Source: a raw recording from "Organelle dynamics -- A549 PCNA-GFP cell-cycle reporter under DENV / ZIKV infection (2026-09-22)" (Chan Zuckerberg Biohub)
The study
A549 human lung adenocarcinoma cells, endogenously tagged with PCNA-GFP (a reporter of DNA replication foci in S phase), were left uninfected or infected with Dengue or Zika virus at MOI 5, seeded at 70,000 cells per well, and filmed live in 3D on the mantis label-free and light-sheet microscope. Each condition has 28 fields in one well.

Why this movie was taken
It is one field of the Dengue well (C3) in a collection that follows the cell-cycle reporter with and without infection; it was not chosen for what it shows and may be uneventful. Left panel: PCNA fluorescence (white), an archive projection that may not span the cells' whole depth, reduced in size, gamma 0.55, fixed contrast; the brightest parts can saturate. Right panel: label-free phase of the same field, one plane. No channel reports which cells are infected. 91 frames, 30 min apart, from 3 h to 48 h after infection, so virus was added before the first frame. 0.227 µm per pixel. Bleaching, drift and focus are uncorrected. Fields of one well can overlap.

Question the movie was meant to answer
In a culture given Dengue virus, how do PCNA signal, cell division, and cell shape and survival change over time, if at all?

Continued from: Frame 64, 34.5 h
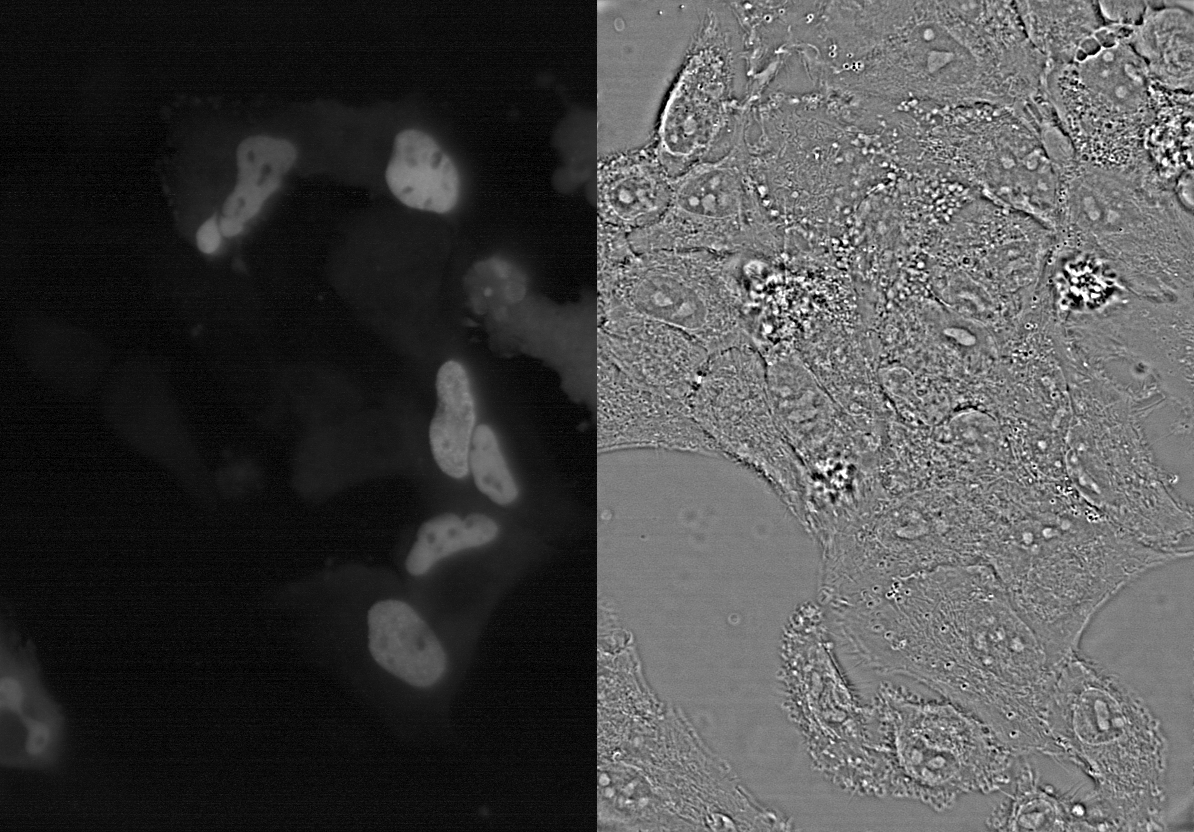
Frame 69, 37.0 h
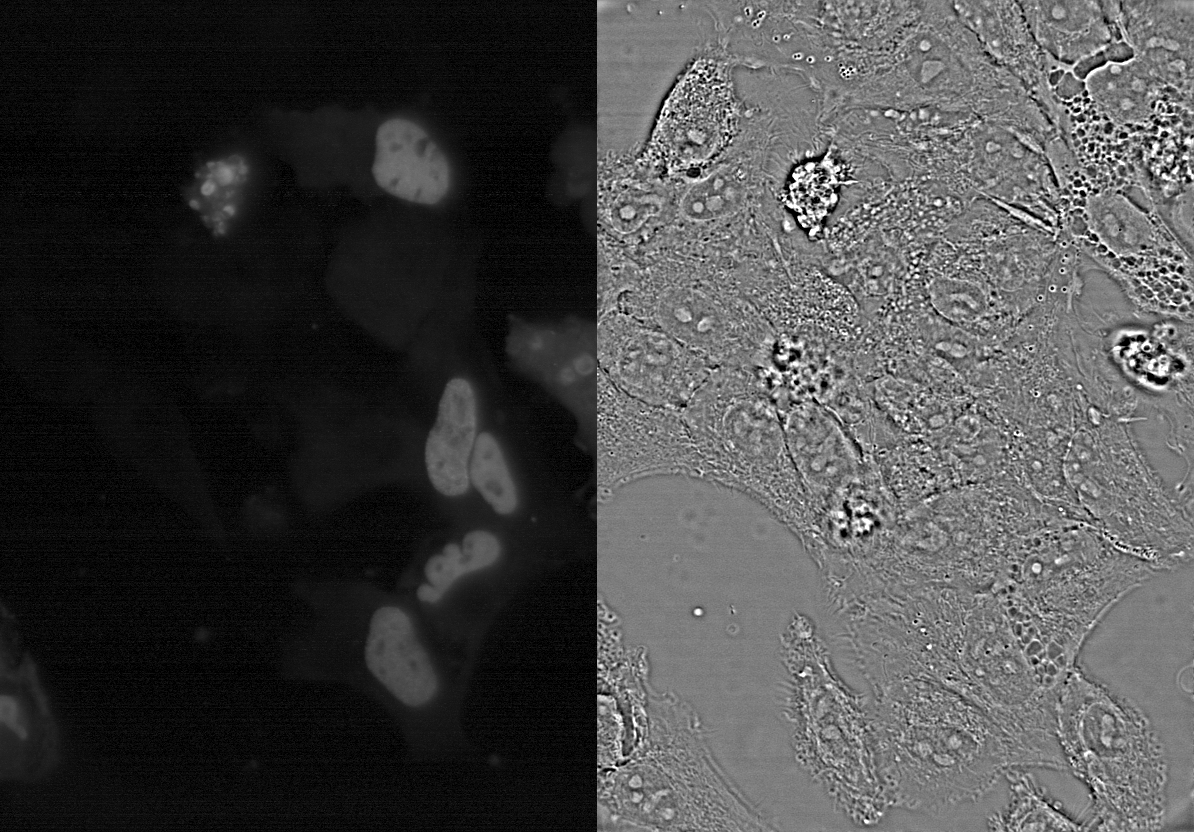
The non-replicating daughter of the 14 h mitosis dies, probably by apoptosis, after about 21 h without visible replication foci. Her nucleus and PCNA-bright micronucleus persist through 35.5 h, by which time a second bud has grown from the nucleus beside the first. By 36.0 h the nucleus has collapsed amid PCNA-filled protrusions, and by 36.5 h it is a cluster of spheres in a compact, refractile body. The micronucleus preceded death by hours, so it may have marked nuclear damage, but cause is unproven. Her sister remains smooth about 8.5 h into a G2-like state, making arrest more likely.

PCNA-positive spheres from the previous death now lie within the outline of the PCNA-filled neighbour and move with it, which favours engulfment, though overlap in projection could mimic it.

Foam-like vacuoles spread through cells at the upper sheet and in one by the lower free edge, suggesting broader stress, possibly viral. One labelled nucleus lobes deeply; the indented one keeps faint grain. No clear division occurs.

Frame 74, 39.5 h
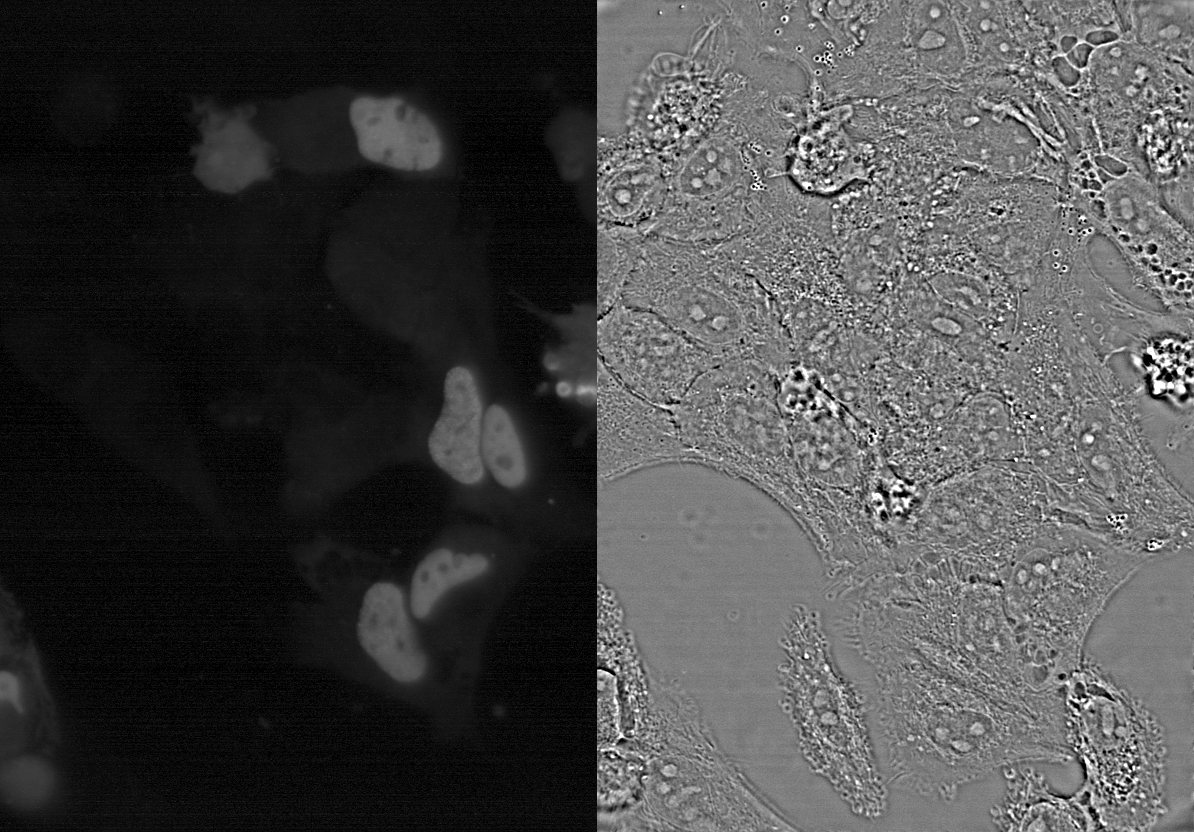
The remains of the daughter that died at 36 h move to a later stage of death. At 38.0 h PCNA has spread through a larger, ragged body with one bright sphere left, and by 39.0–39.5 h it is nearly even as the body turns less refractile. The fragments have probably swollen and released their PCNA, as in early secondary necrosis, though enough signal remains that full rupture is unlikely. The redistribution carries this reading; PCNA dims in intact nuclei too around 37–38 h, so dimming alone does not. The previous death's spheres keep travelling with the PCNA-filled neighbour as it draws away, further favouring engulfment or firm attachment.

An elongated cell on the upper free edge contracts, rounds by 38.5 h and shows dim PCNA. An hour later it has not divided and is granular with a blurred outline, so early death fits better than slow mitosis. A rounded, dim PCNA-positive body also appears in the lower corner cells.

Foam vacuoles shrink in both affected regions, so my stress reading weakens: they are again reversible. The deeply lobed nucleus smooths to a bean. The surviving 14 h sister is now about 11 h into a probable G2 arrest, and the indented nucleus keeps its faint grain.

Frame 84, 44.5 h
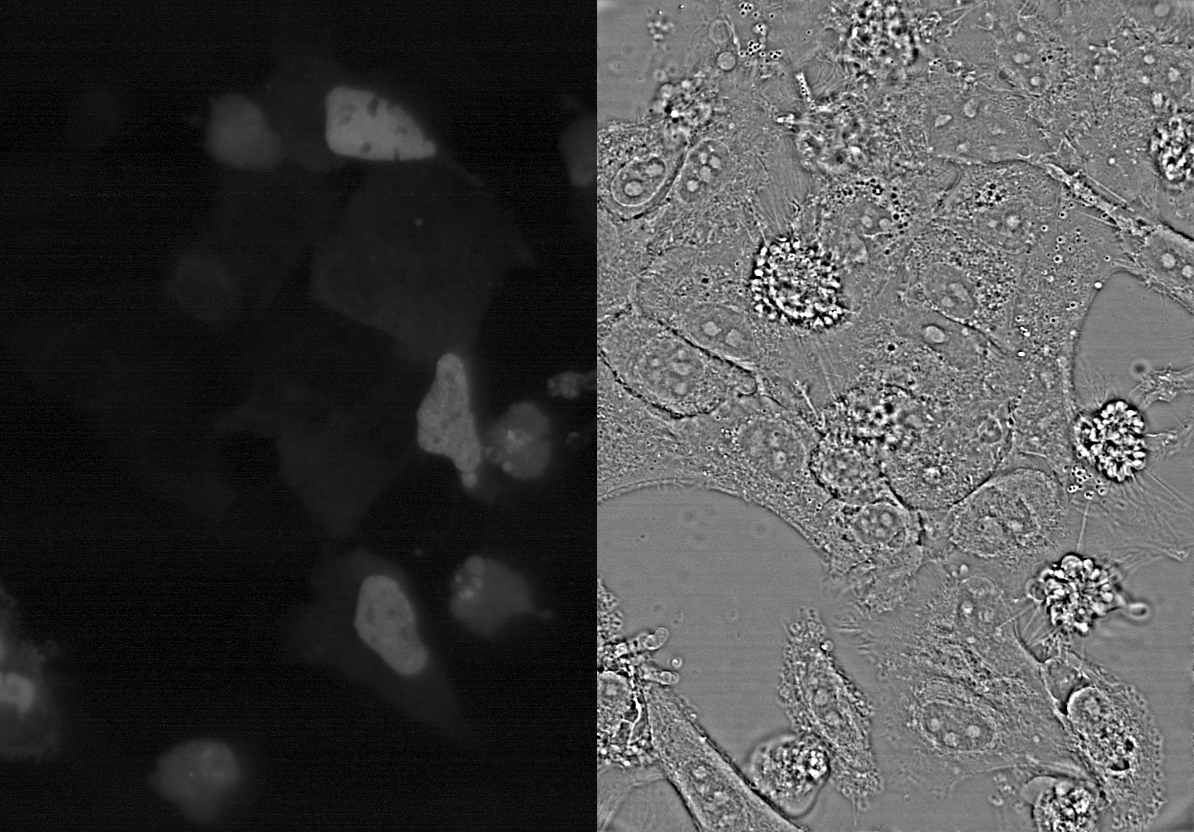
Two PCNA-labelled cells die almost together, probably by apoptosis. They are the sisters born at the 25 h mitosis, and neither showed replication foci in the 18 h since. The bean-shaped nucleus stays smooth but scalloped through 43.0 h, and the oval one beside the indented nucleus flattens and scallops by then. At 43.5 h both have broken into PCNA-positive spheres in refractile, blebbing bodies. By 44.5 h the bodies are compact, with diffuse PCNA around dim fragments, suggesting nuclear leakage. This is the second sister pair to die in step, which favours an inherited state, such as shared infection or damage; one nucleus was oval until about 42 h, so lobing predicts death poorly.

The indented nucleus draws out into a tail as its neighbour contracts. The surviving 14 h sister keeps a smooth nucleus, about 16 h into probable G2 arrest.

Among PCNA-dark cells, the one that rounded at the upper free edge disintegrates into granules by about 41 h, and another becomes a blebbed mass at 41.5 h. Yet one by the gap still rounds at 42.0 h and cleaves into two by 42.5 h, and its daughters respread. The lower-corner body drifts across the gap without respreading, favouring a detached, dying cell. Another cell rounds by 44.5 h with dim PCNA; mitosis and death both fit.

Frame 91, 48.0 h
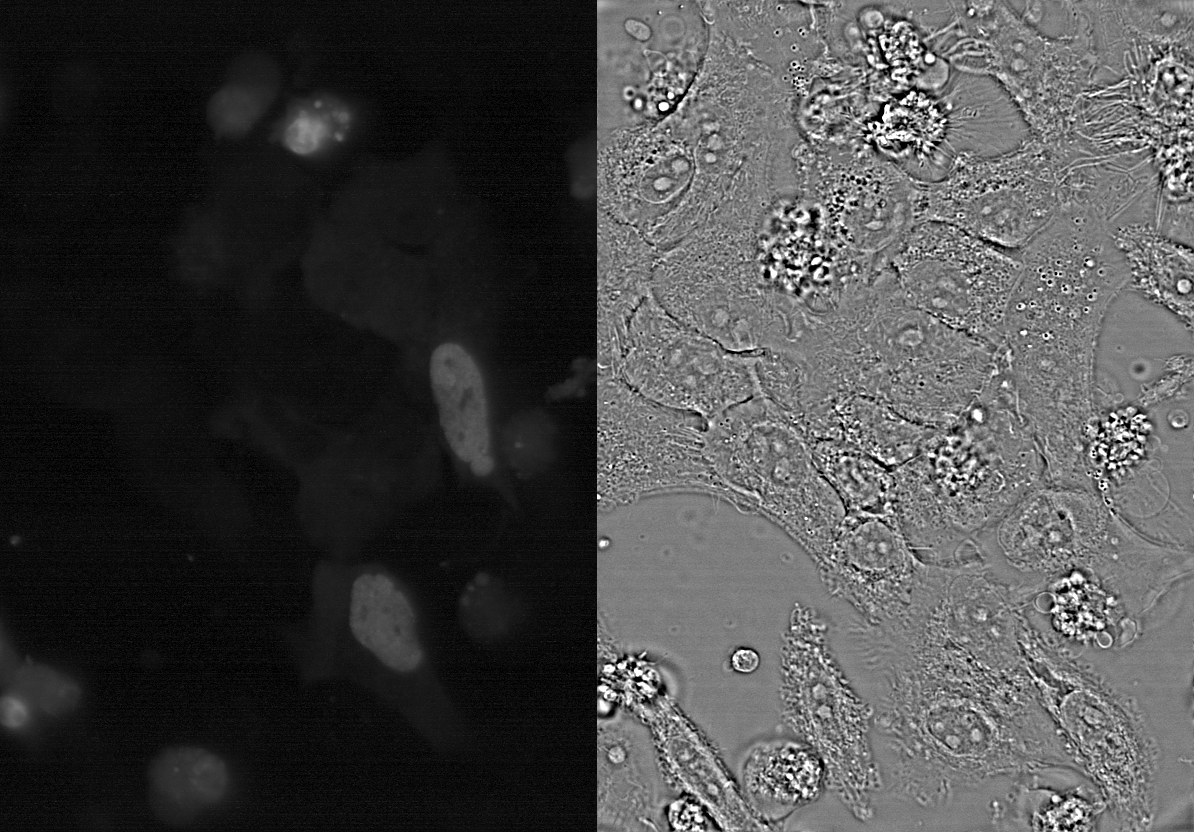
Death now outpaces visible division among the PCNA-labelled cells. The surviving 14 h daughter, whose large smooth nucleus had enlarged over the preceding hours, stays intact through 46.5 h, collapses into a bright compact mass by 47.0 h and sheds PCNA-positive fragments by 48.0 h, probably by apoptosis. She died about 18 h after her foci vanished, with no mitosis seen. Her retraction opens a gap spanned by fibres. A cell by the lower free edge also condenses around 46.0 h and fragments.

The two bodies from 43.5 h progress to secondary necrosis: clear membrane blisters swell beside them, and their PCNA fades, sharply in the lower one by 46.0 h and in the other by 48.0 h, as expected when membranes rupture. The cell rounded at 44.5 h blebs by 45.0 h and never respreads, favouring death over mitosis. A PCNA-dark cell by the gap retracts at 45.0 h and respreads by 46.5 h, possibly dividing.

The indented nucleus shortens its tail and becomes oval, so that deformation was mostly reversible. It and its sister nearer the gap, both born at 3 h, remain intact without having divided again. Many PCNA-dark cells remain spread. In other work, virus-induced death of A549 cells became prominent about 48 h after Dengue infection [PMC3817122], so late infection fits, but no infection marker confirms it here.

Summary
PCNA clamps load onto replicating DNA as foci, unload after S phase, and disperse when the nuclear envelope breaks down at mitosis, so this reporter follows the cycle in cells that express it visibly. Until about 26 h the culture proliferated. Three labelled cells passed from fine foci to few large ones, spent 1–3 h in G2 and divided at 14, 21.5 and 25 h; the two whose S entry was seen replicated for about 10.5–11 h. Cells that entered S later did not follow this course: both daughters of the 3 h division (S entry 11.5 and 14 h) and one 14 h daughter (19.5 h) lost their foci without the few-large-foci stage, and none divided. A first probable death came at 25 h. All six daughters of the 14, 22 and 25 h divisions then died, at 31, 32.5, 36, 43.5 (two) and about 47 h. At 48 h the two intact labelled nuclei fully in view were the 3 h sisters. PCNA-dark cells still divided, clearly at 42.5 h, and many stayed spread.

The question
The movie answers partly: it describes the changes but cannot assign them to Dengue. S entry, completion and division continued early (3–26.5 h; 14.0 h shows foci beside a mitotic cell). Among labelled cells in full view, no S entry followed 19.5 h and no mitosis followed 25 h; apoptosis-like death accumulated (compare 23.5 with 48.0 h). Cells rounded and respread around mitosis, whereas dying cells stayed compact and blebbed; vacuolation was often reversible. In three uninfected fields, labelled cells kept entering S and dividing well after 25 h, with only isolated deaths, while two other Dengue fields also accumulated dead bodies. That makes shared imaging light alone a weaker explanation, but these are single wells and fields may overlap. A PCNA dimming near 37 h also occurred in uninfected fields, so it is not biology. An infection marker and blinded counts across wells are needed. Virus-induced death in A549 cells has been reported as prominent around 48 h [PMC3817122].

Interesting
First, replication may end early. Foci normally grow larger and brighter until S ends [PMC5464964]. The early finishers here did so, and so did six nuclei in two uninfected fields, which then divided after S phases of about 13–21 h. The three later cells instead faded, as did two nuclei in another Dengue field. Incomplete replication, stalled forks or checkpoint arrest could explain this; a brief late stage or poor focus could mimic it. Confidence is moderate for the pattern, low for the cause. EdU pulses, DNA content, γH2AX and viral antigen would test it.

Second, sisters tended to die together: the 22 h pair within 1.5 h, the 25 h pair in the same 30 min interval. The 14 h pair died about 11 h apart, one after budding a probable micronucleus at 29 h, the other after about 18 h in probable G2 arrest. Inherited infection or damage is likely; confidence is moderate with three pairs. Track many sister pairs with an infection reporter.

Third, nuclei re-formed compact at 3.5 and oval at 22.5 h, then lobed within an hour as the cells spread, and several later smoothed out. Cytoskeletal forces probably shape them; confidence is moderate. Image lamin and actin while inhibiting myosin II or disrupting microtubules.

